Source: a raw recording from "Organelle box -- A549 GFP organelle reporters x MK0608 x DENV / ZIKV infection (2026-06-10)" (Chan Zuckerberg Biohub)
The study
Live A549 human lung adenocarcinoma cells carry one GFP organelle marker and one mCherry virus reporter. Wells are uninfected or infected, with MK-0608 (an inhibitor of viral genome replication) or its solvent DMSO. For this marker, uninfected and dengue wells were filmed with each treatment; several fields were taken per well, and they may overlap.

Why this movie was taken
It is one field of the dengue virus plus DMSO (vehicle) arm, filmed as part of a systematic collection and not chosen for what it shows. Top left: GFP-TOMM20, mitochondrial outer membrane (maximum projection, perhaps not the whole cell depth). Top right: label-free phase, one plane. Bottom left: mCherry pAL40, a dengue infection sensor; from general knowledge, such sensors are anchored in the endoplasmic reticulum and move to the nucleus when cut by the viral protease. Bottom right: merge, GFP green, mCherry magenta. Four frames at 0, 6, 12 and 18 h after the first; filming began a few hours after virus addition, dose not given. Spinning-disk confocal, 0.352 µm per pixel, fixed contrast, gamma 0.7; bright parts may saturate. No bleaching, drift or focus correction. Cells can move, divide or detach unseen between frames.

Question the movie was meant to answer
In dengue-exposed cells without antiviral, do sensor location and brightness, mitochondrial arrangement and cell appearance change over 18 h, and in which cells?

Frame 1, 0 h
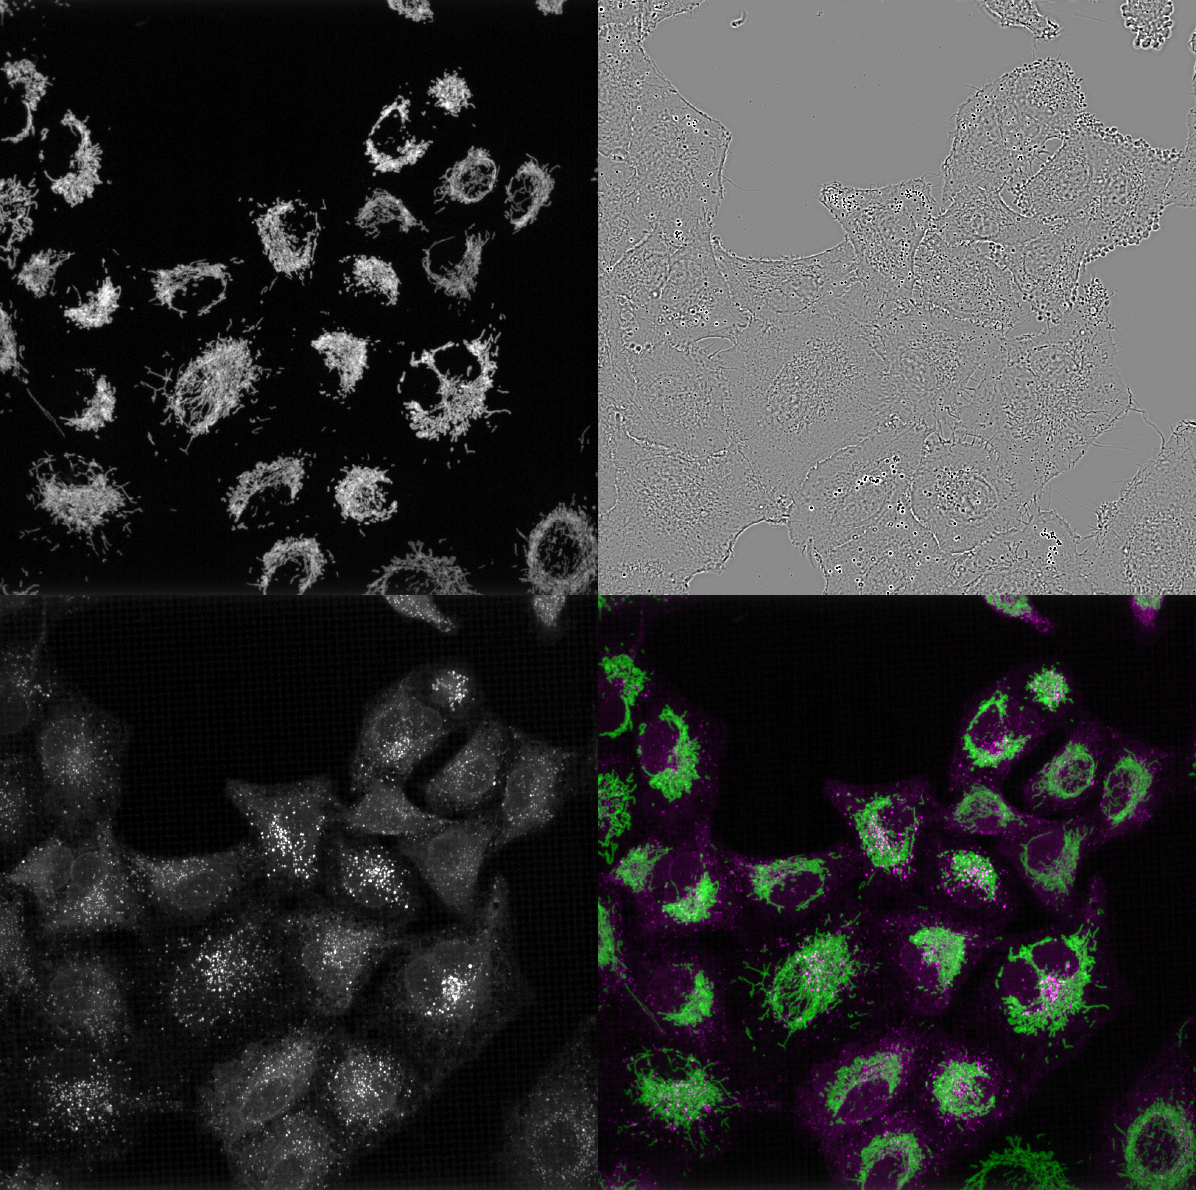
These A549 lung epithelial cells form a loose sheet with cell-free gaps. Their mitochondria, marked by GFP-TOMM20 in the outer membrane, normally ride microtubules and keep fusing and dividing, which sets the network's shape. In other work, dengue virus enters by endocytosis, translates its polyprotein at the endoplasmic reticulum (ER) and replicates in remodelled ER membrane; its NS2B-NS3 protease cuts that polyprotein and some host proteins, including mitofusins (PMC4696832). A comparable ER-anchored sensor stays tethered until this protease releases its tag into the nucleus (PMC9640912). With only DMSO present, nothing blocks genome replication, so the movie asks which cells reach that point.

At this first time point, no cell shows clear protease activity: sensor signal is mostly a dim cytoplasmic haze, and no nucleus fills above it. Thin sensor rims outline many nuclei, as expected if uncut sensor sits in the nuclear envelope, which is continuous with the ER. Several cells also carry bright perinuclear puncta, probably lysosomes holding degradation-resistant mCherry, though sensor aggregates are possible; they vary between cells and are not evidence of cleavage. Mitochondria are largely tubular, gathered in rings or one-sided crescents around nuclei, with loose filaments reaching outward. One large cell is probably binucleate: two adjacent rims coincide with two voids in its mitochondrial network, and a cell at the upper right has a similarly lobed or double outline. Most cells are flat and attached, but some edges bear bleb-like beads, a sign of local stress or membrane activity that cannot yet be assigned to virus.

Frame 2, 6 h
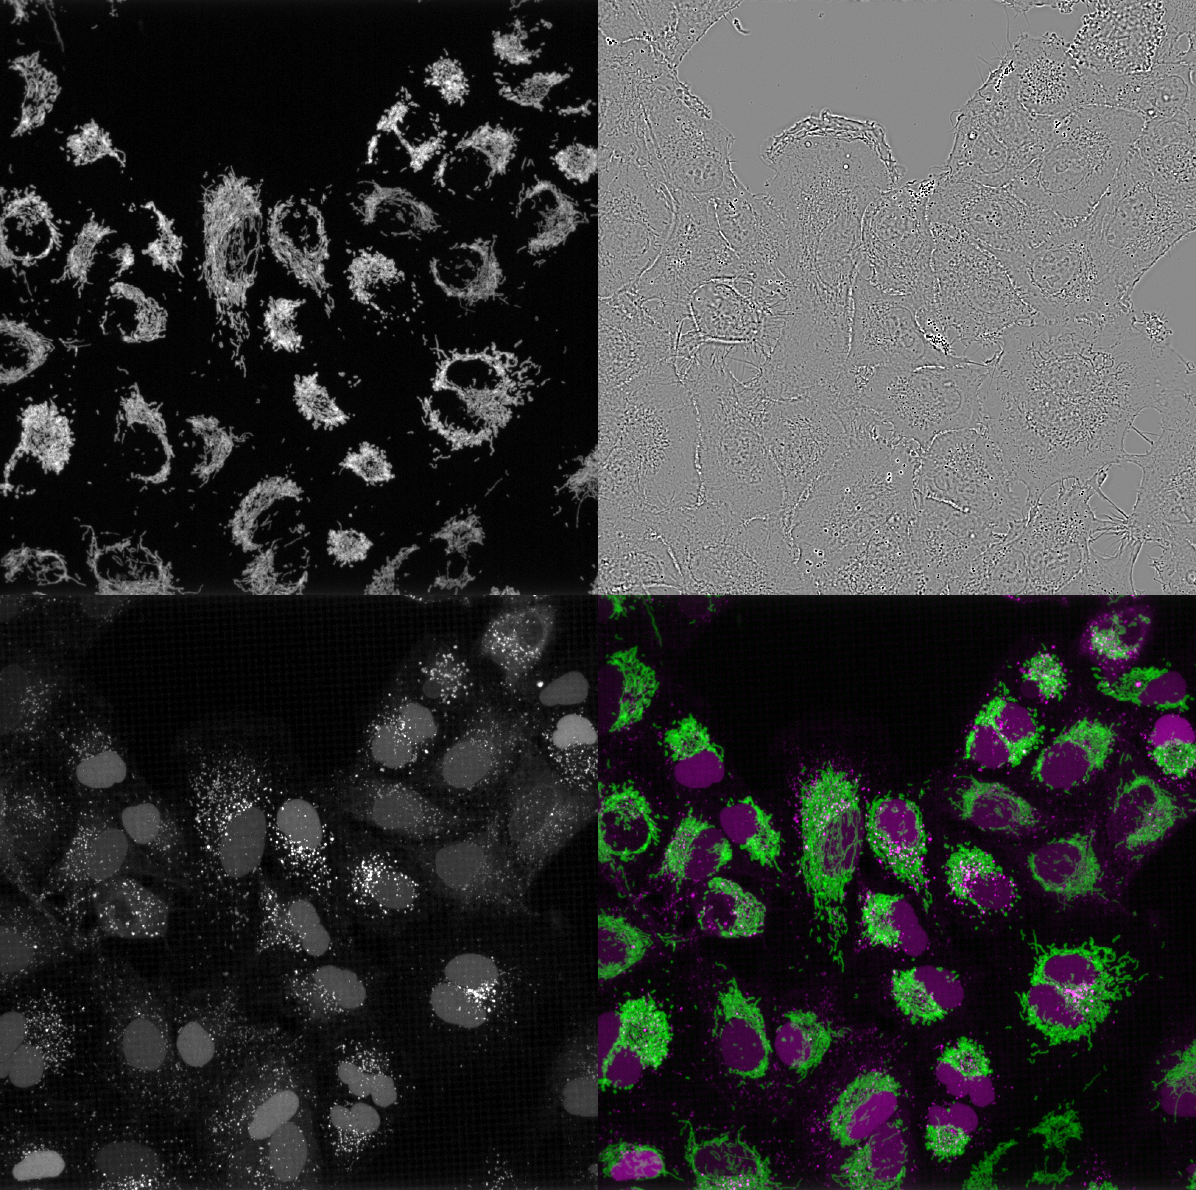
Dengue protease has probably become active across most of this sheet: sensor mCherry now evenly fills most nuclei while the cytoplasmic haze has dimmed, as expected if NS2B-NS3 frees the tag from the ER for nuclear import. Response is uneven: some nuclei are bright, others faint, and a few cells, including ones near the right and upper right edges, keep mainly cytoplasmic signal. They may be uninfected or at an earlier stage. The perinuclear puncta persist, so that pool was not released. In the large cell both outlined nuclei are now filled.

Mitochondria do not collapse along with this. Most sensor-positive cells keep tubular rings or crescents; one more punctate network resembles one already there at 0 h. Cells also remain motile: one sends a broad ruffled lamellipodium into the gap, its mitochondria stretched along that axis. Some have probably divided: low in the sheet, a puncta-rich cell has given way to two smaller ones that mirror each other, each with puncta, a mitochondrial cap and a filled, lobed nucleus. Much of the beaded edge is gone, and the most beaded cell left, at the upper right edge, has an unfilled nucleus, so beading does not follow protease activity. Protease activity therefore precedes any obvious cell damage here.

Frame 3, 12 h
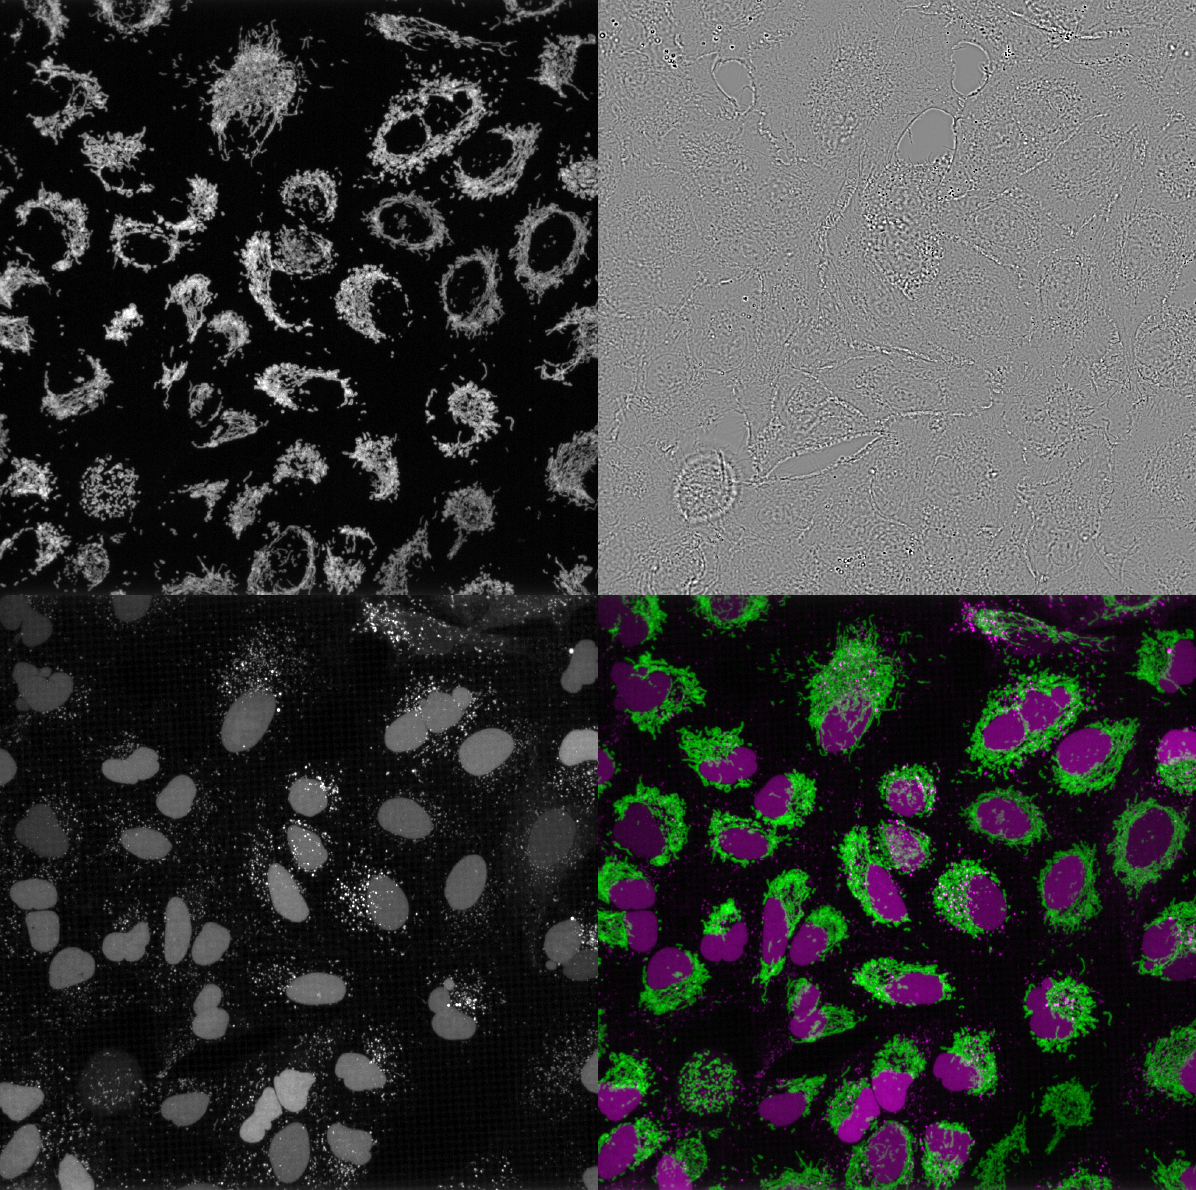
Dengue protease activity has probably spread to almost every cell with measurable sensor: mCherry fills most nuclei more brightly and uniformly, while cytoplasmic haze has nearly gone. Several nuclei that can be followed have about doubled in brightness since 6 h, so cleaved tag has kept accumulating. A stretched cell at the upper edge still lacks a filled nucleus, and one near the right edge combines a dim nucleus with haze, so some cells lag or remain uninfected. Two lower-right cells have mitochondria but almost no sensor; they may not express it, and their infection cannot be judged.

The sheet stays functional, spreading to close the large gap to a few small holes. Mitochondria remain mostly tubular rings or crescents, without consistent fragmentation. One exception, at lower left, is rounded, with punctate mitochondria and diffuse sensor without a distinct nucleus. This suggests mitosis, when mitochondria divide and nuclear-envelope breakdown would disperse released mCherry; death-related rounding is possible. Beside one hole, two compact cells have granular surfaces and mitochondria crowded over their nuclei: recent daughters or early stress. Cytopathic damage is thus not widespread, despite near-general sensor activation.

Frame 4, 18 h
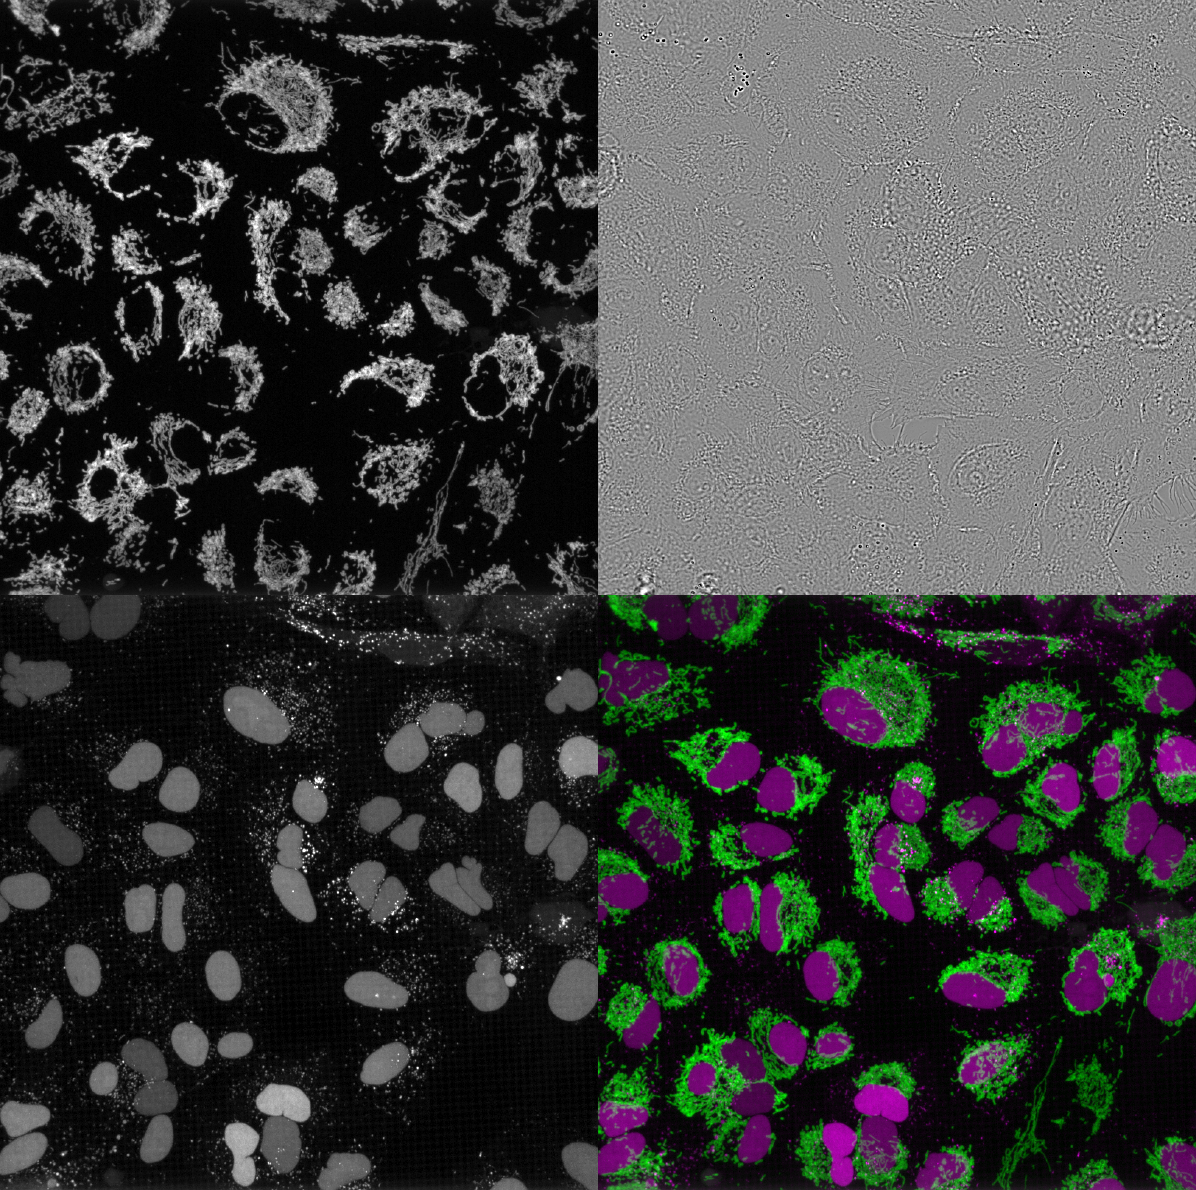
These dengue-exposed cells keep dividing despite apparent protease activity. Several cells with a single sensor-filled nucleus have been replaced by close pairs of smaller filled nuclei, each with its own mitochondrial crescent. In the clearest, centrally, both daughters inherit the bright puncta. Daughter nuclei are at least as bright as the mother nucleus was, so released tag is probably re-imported once their envelopes re-form. In most undivided nuclei that can be followed, sensor brightness has risen only slightly, by about a tenth, so accumulation has slowed. The hazy, dim cell near the right edge is apparently now a filled pair, about twice as bright, so it was late rather than resistant.

The rounded lower-left cell is gone and two dim nuclei lie nearby, favouring mitosis over death. Granular surfaces around new pairs likewise favour recent daughters.

The stretched upper-edge cell still lacks a nucleus brighter than its cytoplasm, and the two lower-right cells remain almost without sensor.

The sheet has closed further and mitochondria stay mostly tubular. One rounded, hazy body at the right edge may be dying or detached, as may a small disc at the bottom edge; another rounded cell, cut off by the left edge, could be dying or dividing. Widespread cytopathic damage is still absent.

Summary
In this system, dengue's NS2B-NS3 protease, made at the ER, should cut the sensor and free mCherry to enter nuclei. At 0 h, A549 cells held cytoplasmic haze, thin nuclear-envelope rims and perinuclear puncta, with no clearly filled nucleus. By 6 h most nuclei were filled and the haze had dimmed, so the protease was probably already active in most cells, though unevenly. By 12 h nuclei were brighter and more uniform, several of them about twice as bright as at 6 h. By 18 h most followed nuclei had gained only about a tenth more, so accumulation had slowed; whether release fell or loss rose is not shown.

The cells stayed viable meanwhile. They spread into the gaps, almost closing the sheet by 12 h, and mirror-image pairs at 6 h, a rounded cell at 12 h and paired nuclei at 18 h indicate continued division. Mitochondria stayed mainly in tubular rings or crescents. Sensor activation therefore came well before any widespread cytopathic damage, which these 18 h do not show.

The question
The movie answers this partly. Sensor location changes clearly between 0 and 6 h in most cells expressing it, and nuclear signal strengthens by 12 h. The exceptions are a stretched upper-edge cell with haze and puncta but no bright nucleus (12 and 18 h), a late cell near the right edge, and lower-right cells with too little sensor to judge. Mitochondria show no consistent rearrangement in sensor-positive cells at any time. Cell appearance changes mainly through spreading, crowding and division, with a few possibly dying bodies at 18 h. This field alone cannot establish viral causation, but others support it: three uninfected fields (two DMSO, one MK-0608) kept haze and unfilled nuclei for 18 h, a second dengue-DMSO field repeated the filling, and one dengue field with MK-0608 began filling only by 12 h, so the inhibitor delayed rather than abolished it there. These are single fields from few wells. Six-hour gaps also hide onset times and many cell identities.

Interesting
1. Sensor-positive cells apparently divide, since close pairs of filled nuclei appear, most clearly by 18 h. Early infection may not block mitosis, and division could pass replication sites to daughters. Confidence is moderate, because neighbours can mimic daughters. Envelope breakdown alone is unlikely to explain filling, since close pairs in an uninfected field keep unfilled nuclei. Test with 10-minute imaging, a histone marker and NS3 staining.

2. Several nuclei are lobed or have small satellite bodies (upper left and right at 12 and 18 h). The upper-right one was probably already double or lobed at 0 h, where sensor rims outline it, and lobed nuclei also occur in the MK-0608 dengue field before any filling. At least some therefore precede visible protease activity, favouring ordinary A549 aneuploidy or earlier mitotic errors, though viral stress could add more. Compare DNA and lamin staining across arms.

3. Mitochondria remain tubular although dengue protease cleaves mitofusins, and expressing it fragments mitochondria; in infected A549 cells only a portion of mitofusin is cut (PMC4696832). Cleavage here may be too limited, or balanced by reduced fission. Confidence is high that there is no gross fragmentation, since the share of small fragments stays near 9% and close to uninfected fields, low on mechanism. Measure mitofusin cleavage, DRP1 phosphorylation and network length in single cells against nuclear sensor level.

